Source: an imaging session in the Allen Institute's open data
# Somatostatin cells that arrive late for a new picture and wake up for a film

For an hour, a mouse watched flashed photographs and licked for water whenever the photograph changed. In one patch of its primary visual cortex, the inhibitory neurons that make somatostatin (Sst) mostly kept quiet. Three cells produced most of the detected activity. At the moment that mattered, the first flash of a changed picture, the population took about 50 milliseconds longer to reach half its peak than it did for a repeat.

Then the task ended and a film began. Eleven of the 17 recorded cells produced more activity events in those five minutes than in the whole hour of the task. One cell went against the rest: it fired most on a blank screen and in the film's lulls, and the mouse's pupil tended to widen just after it did.

## The cells and the experiment

Other work has established the outline of this circuit. Sst cells inhibit the dendrites of excitatory pyramidal neurons and collect excitation from a wide region of cortex (Adesnik et al., 2012). The synapses that excite them facilitate, growing stronger during a train of spikes, so their inhibition comes with a delay (Stachniak et al., 2023). They and a second class of inhibitory neuron, the VIP cells, suppress each other, with Sst cells favouring strong stimuli and VIP cells weak ones (Millman et al., 2020).

This Allen Institute session followed 17 Sst-labelled cells in a six-month-old male mouse, in a single plane 275 micrometres deep, around the lower part of layer 2/3. The cells carried the calcium indicator GCaMP6f and were imaged 31 times a second. Responses are given as percentage rises in fluorescence. An "event" is a detected jump in calcium, probably several spikes, so a silent cell may still have been firing slowly.

One of eight photographs appeared for a quarter of a second every three quarters of a second, repeating until it was swapped for another. There were 120 changes, and 164 flashes were unexpectedly omitted. The mouse had trained on other pictures and was seeing this set for the third session. Five minutes of grey screen came before and after the task, followed by ten showings of a 30-second film.

The mouse caught 83 of 115 scored changes, typically licking after 380 ms, but it guessed a great deal. It also licked on 9 of 16 sham changes and cut short 85% of trials by licking early. A trace of screen light reached the microscope within one frame of each logged flash time, which confirms that the clocks agree.

## 1. The film recruits cells that the task barely touches

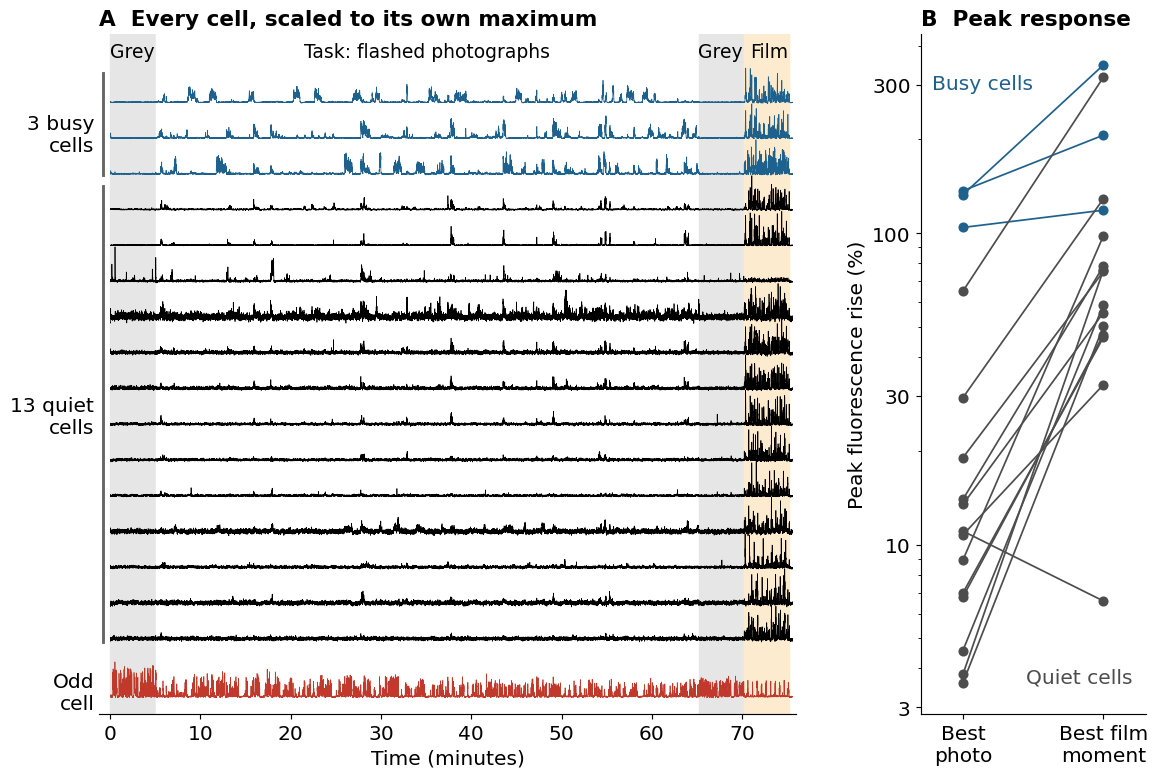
The cells fall into three descriptive groups: three that were busy during the task, thirteen that were quiet, and one odd cell. Population figures below refer to the first sixteen.

These cells needed something to look at. In nearly ten minutes of grey screen they produced 39 events among them, 23 from a single cell. During the task the median cell produced 1.0 event a minute. During the film it produced 19.

The film did more than fill the grey gaps between flashes, because peak responses rose too. The median cell brightened by 12% for its best photograph and by 76% at its best moment of the film, with both favourites chosen on separate trials. Fifteen of the sixteen cells preferred the film, by a median factor of 4.6. They followed it faithfully, with a median correlation of 0.65 between showings, against about 0.1 at most for time-shifted traces. The exception was a cell that responded mainly when one photograph switched off.

The mouse neither ran nor licked during the film, and its pupil was only 3% wider than in the task. Stretches of the task with the same stillness and pupil size still gave one event a minute, as did its last ten minutes, which argues against arousal and slow drift. Subtracting all the glow of the surrounding axons and dendrites, the neuropil, left the film's advantage intact.

Facilitating input is one possible explanation. A moving scene can keep pyramidal cells firing for seconds, whereas a flash may end before most Sst cells are fully engaged. But the film also offers many more scenes, and content mattered: the most effective photograph drew 7 events a minute from the median cell. The pictures' recent introduction may matter too, since Sst cells in layer 4 respond more as a grating becomes familiar over days (Hayden et al., 2021). This session cannot separate motion, duration, content and familiarity, or the end of the task itself. It does show that the quiet cells were capable of large responses.

## 2. Three specialists, and one picture that calls up the rest

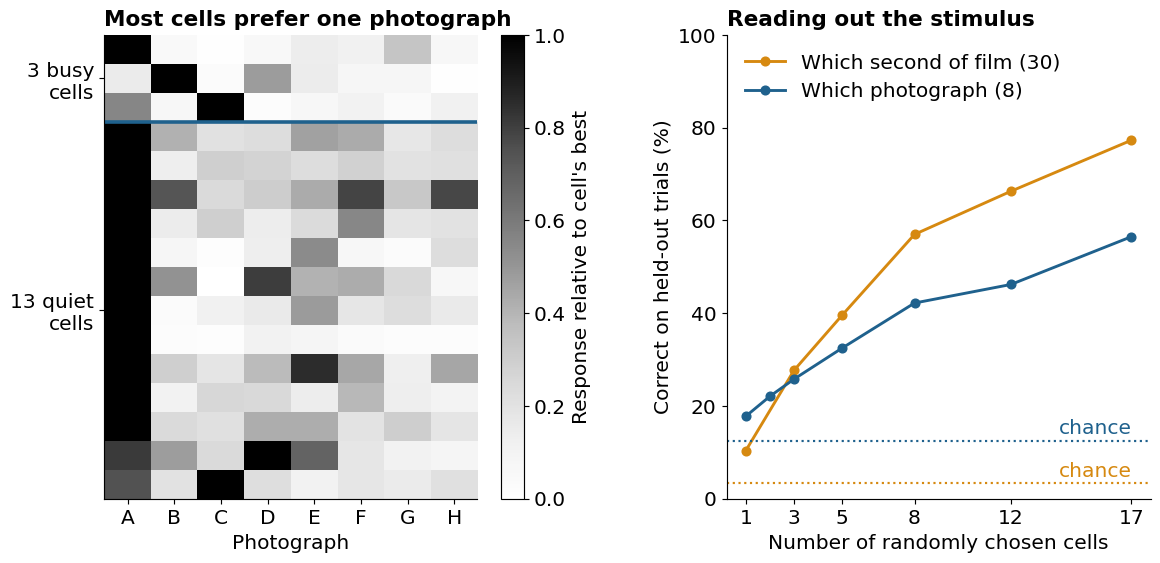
The three busy cells produced 78% of the population's events during the task, and 88% when events are weighted by size. They were also among the four brightest cells, so easier detection probably inflates their share. Each had a different favourite, labelled A, B and C in the figure. Each produced an event on about 70% of the flashes of that favourite and nearly ignored most other pictures. On a sparseness scale where 0 means equal responses to all eight pictures and 1 means a response to only one, they scored 0.72 to 0.76.

The quiet cells were much more alike. Eleven of the thirteen preferred photograph A, making twelve of sixteen in all. The count was twelve in each half of the session, and eleven after full subtraction of the neuropil. Photograph A raised the population's fluorescence by 14%, and the other seven by 2 to 6%.

Detected activity was therefore very sparse from moment to moment. On 57% of flashes no cell produced an event, and on another 34% just one did. Four or more cells joined in on only 127 flashes, and 111 of these showed photograph A, although it made up just a tenth of all flashes.

In the film, crowds were common. At least half the cells were active in 13% of three-quarter-second intervals, compared with 0.4% in the task and 0.5% expected of independent cells. Much of this was a shared response to the same scenes, but the cells also varied together from one showing to the next (mean correlation 0.44). The single events grew as well. Fourteen of the sixteen cells had larger events in the film than in the task, and the median cell's were 38% larger. The film built its big responses mainly from more events in more cells, and partly from bigger ones.

A plausible reading is that most of these cells draw on a common pool of pyramidal neurons and respond only when that pool is strongly driven. The specialists would have additional, more selective input. Why photograph A was so effective is unknown, as the pictures themselves were not available for comparison.

## 3. A handful of cells identifies the scene, but not the mouse's choice

One cell, taken at random, identified which photograph had just flashed 18% of the time on held-out trials, where chance is 12.5%. Eight cells reached 42% and all seventeen reached 57%. The three specialists alone reached 48%, well ahead of the other fourteen together at 35%.

In the film the specialists lost their advantage. All seventeen cells identified which of its 30 seconds was playing 77% of the time, against a chance level of 3%, or about 60% from a glimpse as brief as that used for the photographs. The three specialists managed 26%, about as much as three other cells taken at random, and the other fourteen together 69%. The population's average activity alone gave just 11%. Although the cells tended to rise together, each had its own pattern of peaks, as expected if each samples a somewhat different set of pyramidal cells. Sst activity here carries detail about the scene as well as its overall strength.

Behaviour was much harder to read. On a scale where 0.5 is chance and 1 is perfect, the cells' responses separated running from stillness at 0.62. Their activity in the first quarter second of a change separated hits from misses at 0.48, which is no better than chance. With only 32 misses, a weak relation to choice could have escaped notice.

## 4. The response to a changed picture builds late

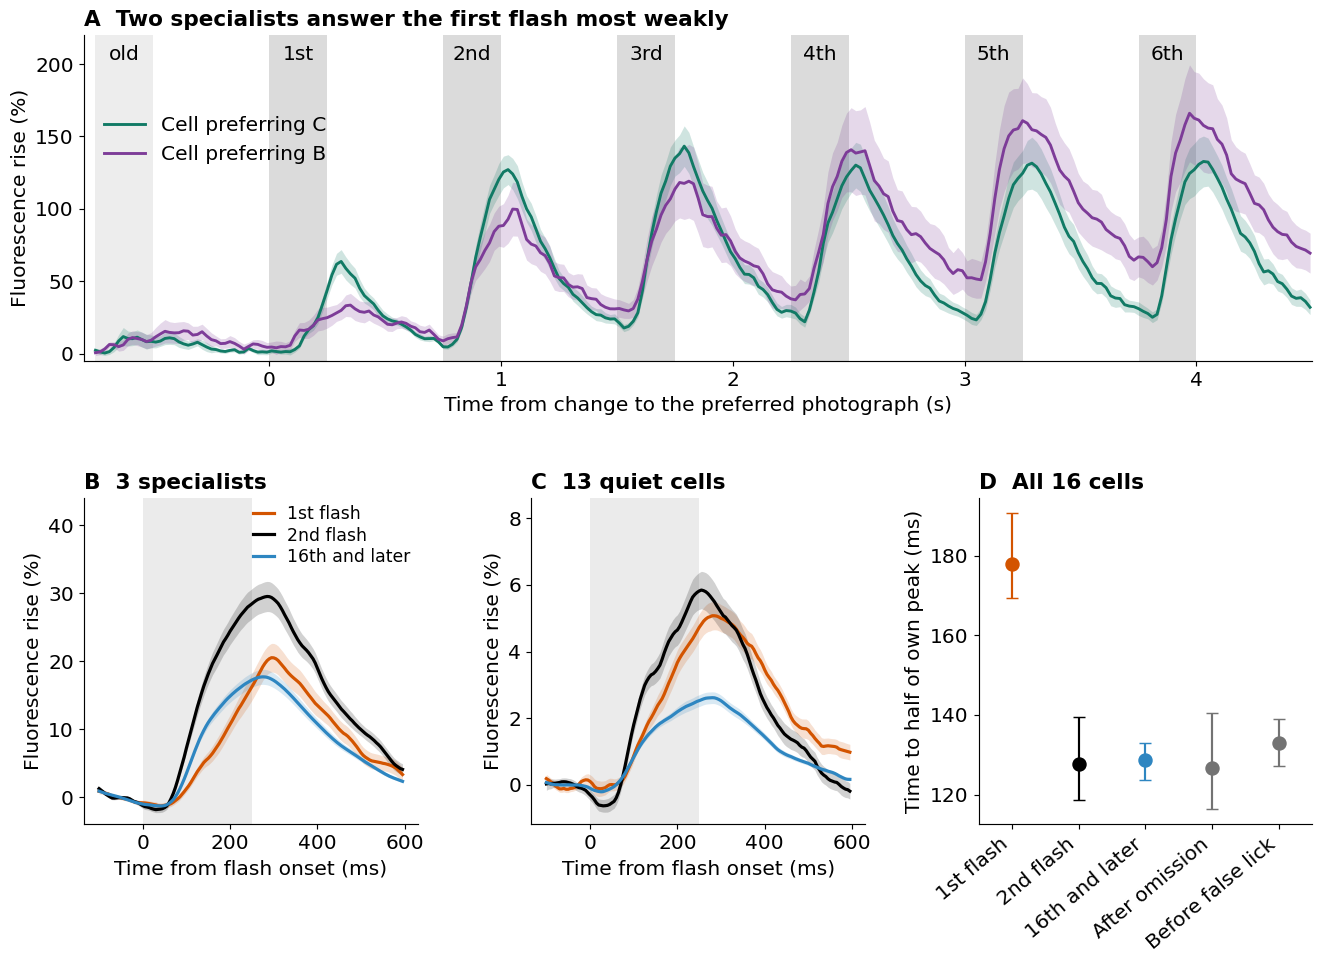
On the first flash of a changed picture, the population reached half its peak at 177 ms. On the second flash it did so at 128 ms. The difference, across 114 changes, was about 50 ms, with a 95% interval of 36 to 63 ms. All eight photographs showed it, with delays from 30 to 83 ms, and so did the thirteen quiet cells taken on their own (38 ms), though their small signals are hard to separate from the neuropil.

One exposure was enough to complete the shift. From the sixteenth flash onward the timing was still 128 ms. The speeding also survived an omission: after 1.25 seconds of grey screen, the returning picture was answered at 127 ms. Something in the pathway retained which picture had been shown, and retained it across a missing beat.

That result also argues against an artefact of the indicator. Calcium left over from one flash might make the next response look faster, but after an omission it had largely cleared. Nor was the screen slow, since its stray light arrived at the same time for first and second flashes. Repeats seen with a small pupil were as fast as any others (126 ms).

Late did not mean weak. A changed picture drove the population to a peak of 8%, against 5.4% for a long-repeated one, so it had further to climb. It passed the long-repeated picture's halfway level only about 15 ms behind, and had overtaken it by 190 ms. In this comparison the lag belonged to the three specialists, which trailed by about 50 ms. The quiet cells started just as promptly for a changed picture as for a long-repeated one, and rose nearly twice as high.

The slower rise followed the picture rather than the decision. It was present when the mouse missed the change and got no water (40 ms, interval 17 to 57). It was essentially absent when the mouse wrongly licked at a repeat (133 ms). The mouse licked at half of the pictures that followed an omission, twice its usual rate, yet the Sst cells timed these as repeats.

A possible consequence is that the dendrites served by the specialists are briefly less inhibited when a picture changes, in an interval that closes well before the typical lick. Pyramidal cells were not recorded, however, and the delay on missed changes shows that it does not guarantee detection.

The cause is a guess. Synapses from the pyramidal cells that represent a picture may stay facilitated for a second or more, so that the next flash brings Sst cells to threshold sooner. Alternatively, a change may briefly excite VIP or other inhibitory cells that hold them back. The delay could also be inherited from earlier stages of the pathway.

## 5. Two specialists grow with repetition before the population fades

Sensory neurons commonly respond most to the first appearance of a stimulus. Two of the specialists did the opposite. Averaged over its response, the cell preferring C brightened by 38% for its first flash and 94% for the second, and it grew on all 16 occasions. The cell preferring B went from 20% to 68%, growing on 13 of 14. Both also grew after the few changes to these pictures that went unrewarded.

Growth was less general than the shift in timing. The third specialist showed no reliable increase for its favourite, and the neuropil peaked at the same height on both flashes, although it too was late on the first, by 34 ms. In the 14 changes with no licking on either flash, the population kept its delay but did not grow, so arousal may contribute to the increase.

Growth even differed within one cell. The cell that more than doubled its response to C gave equal first and second responses to A, at 61% and 63%, while still speeding up by about 50 ms. This suggests that the effect depends on the inputs a picture engages. Weaker input may need priming to drive the cell fully, whereas for stronger input priming only saves time.

Over longer periods the cells faded. In 62 long runs of one picture, the population response fell by a third between flashes 2 to 4 and flashes 21 to 30. The pupil narrowed over the same period, so adaptation and waning arousal probably both contribute. Other work has found that some Sst cells strengthen and others weaken during a sustained stimulus (Heintz et al., 2022). Here the population did one and then the other.

## 6. Arousal amplifies the response to pictures

The mouse moved on its wheel for only a tenth of the task, at a slow 2 to 3 cm a second on average. Even so, responses to the same photographs were 45% larger when it moved, whereas shifting the running record in time gave changes within about 18%. Twelve of the sixteen cells increased significantly and one decreased, by 31%. The three specialists gained 36 to 54%. On the grey screen, about a minute of movement left the cells nearly silent.

Movement itself was not required. With the mouse standing still, responses were 46% larger when the pupil was in its widest third than in its narrowest, and all sixteen cells shifted in that direction. The effect held late in a run of repeats and away from licks. Compared with stillness at a similarly wide pupil, movement added only 17%, which could not be told from chance.

This agrees with reports that locomotion boosts Sst cells during visual stimulation but does little for them in darkness (Pakan et al., 2016), particularly when stimuli are large (Dipoppa et al., 2018). The likely route is that arousal strengthens the visual drive from pyramidal cells by more than any added inhibition from VIP cells takes away.

## 7. One cell fires in the others' silences

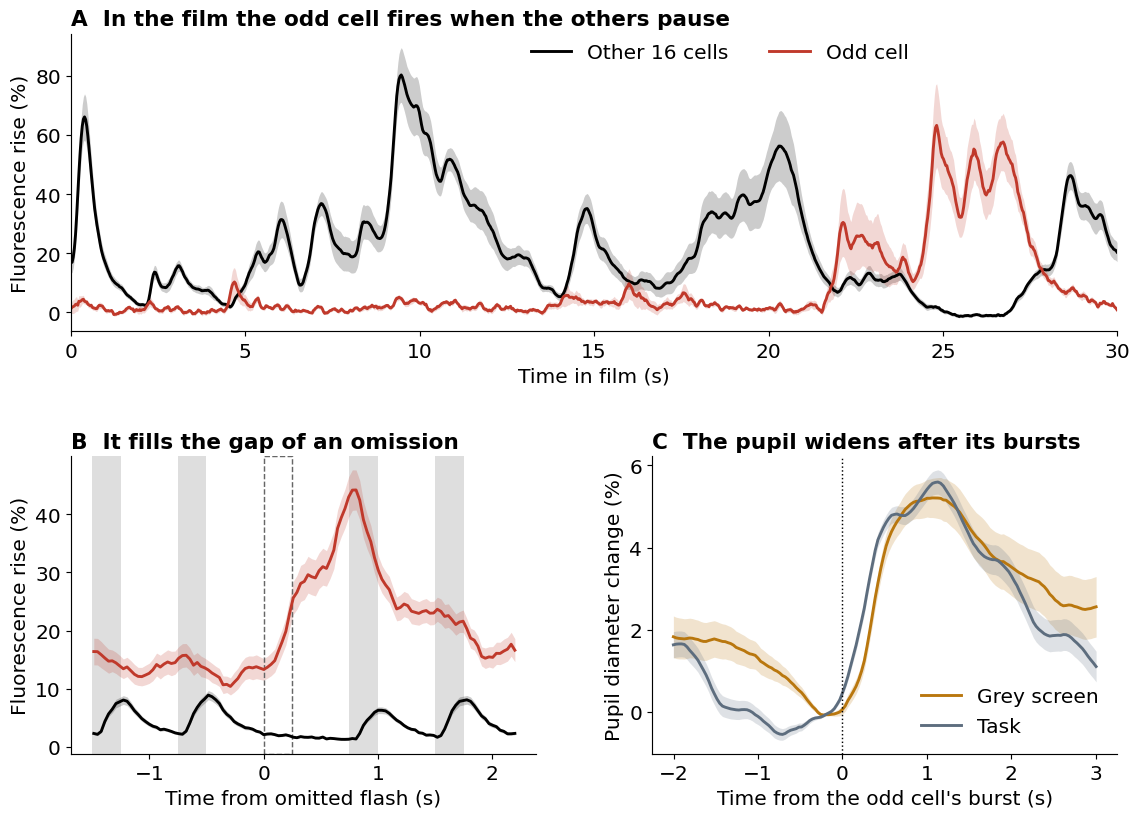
The odd cell was most active with nothing to see. It produced large bursts, which rose in about 0.2 seconds and fell by half in another 0.5. They came 18 times a minute on the grey screen, 11 times a minute in the task and 5 times a minute in the film.

Its average response to the film was negatively correlated with that of every other cell, at −0.20 to −0.45. Of its 26 bursts during the film, 23 fell in one 5.5-second passage in which the population was at or near its quietest. In the task it burst about three times as often between pictures as during them. It was no mirror image of the others there, however, and burst most during runs of A and C, two pictures that drove them well. Movement, which strengthened its neighbours, cut its rate from 12 bursts a minute to 4, mostly by removing bursts that accompanied licking.

Omissions were especially effective. The other cells simply decayed toward rest, but the odd cell burst during 44% of omissions, compared with 13% of ordinary flash cycles, or 33% against 8% when the mouse was not licking. Its overall rate during omissions was twice that on a steady grey screen, so the absence of a picture is not the whole explanation. A rebound from inhibition or an expectation of the flash could supply the rest.

Its bursts also marked brief rises in alertness. On the grey screen the pupil widened after 81% of 176 bursts, by 5% on average across all of them, peaking a second later. This held when the mouse did not lick. In the task the widening was bound up with licking: 47% of bursts came within half a second of the start of a licking bout, twice the chance level. The brain shifted very slightly at these moments, but it shifted more during running, when bursts became rarer, so tissue motion is an unlikely cause. Because the pupil is sluggish, the order of events does not mean that the cell drives it.

In this task, with familiar pictures, Sst cells as a class respond to the pictures and VIP cells to omissions (Najafi et al., 2025). The odd cell thus resembles a VIP cell, except that running suppressed it. One guess is that it receives an arousal signal, perhaps acetylcholine, which can make it fire only when visually driven inhibition lifts. It may be an unusual Sst subtype, or it may not make somatostatin at all, since a few percent of the cells labelled in this mouse line belong to another class, the fast-spiking interneurons (Hu et al., 2013).

## What this patch of cortex suggests

In this mouse, three sessions into a new set of pictures, Sst activity depended on how long a stimulus had been present as well as on what it showed. A changed picture met a sizeable response that was slow to build. A repeated picture met a prompt one, mostly from a few selective cells, which was amplified by arousal and faded over many flashes. Continuous film brought in nearly all the cells. Excitation that builds with use could contribute to both the slow first response and the power of the film, but this recording does not test it. The proportions come from 17 cells that were active enough to be detected, and another patch of cortex could well divide the work differently.

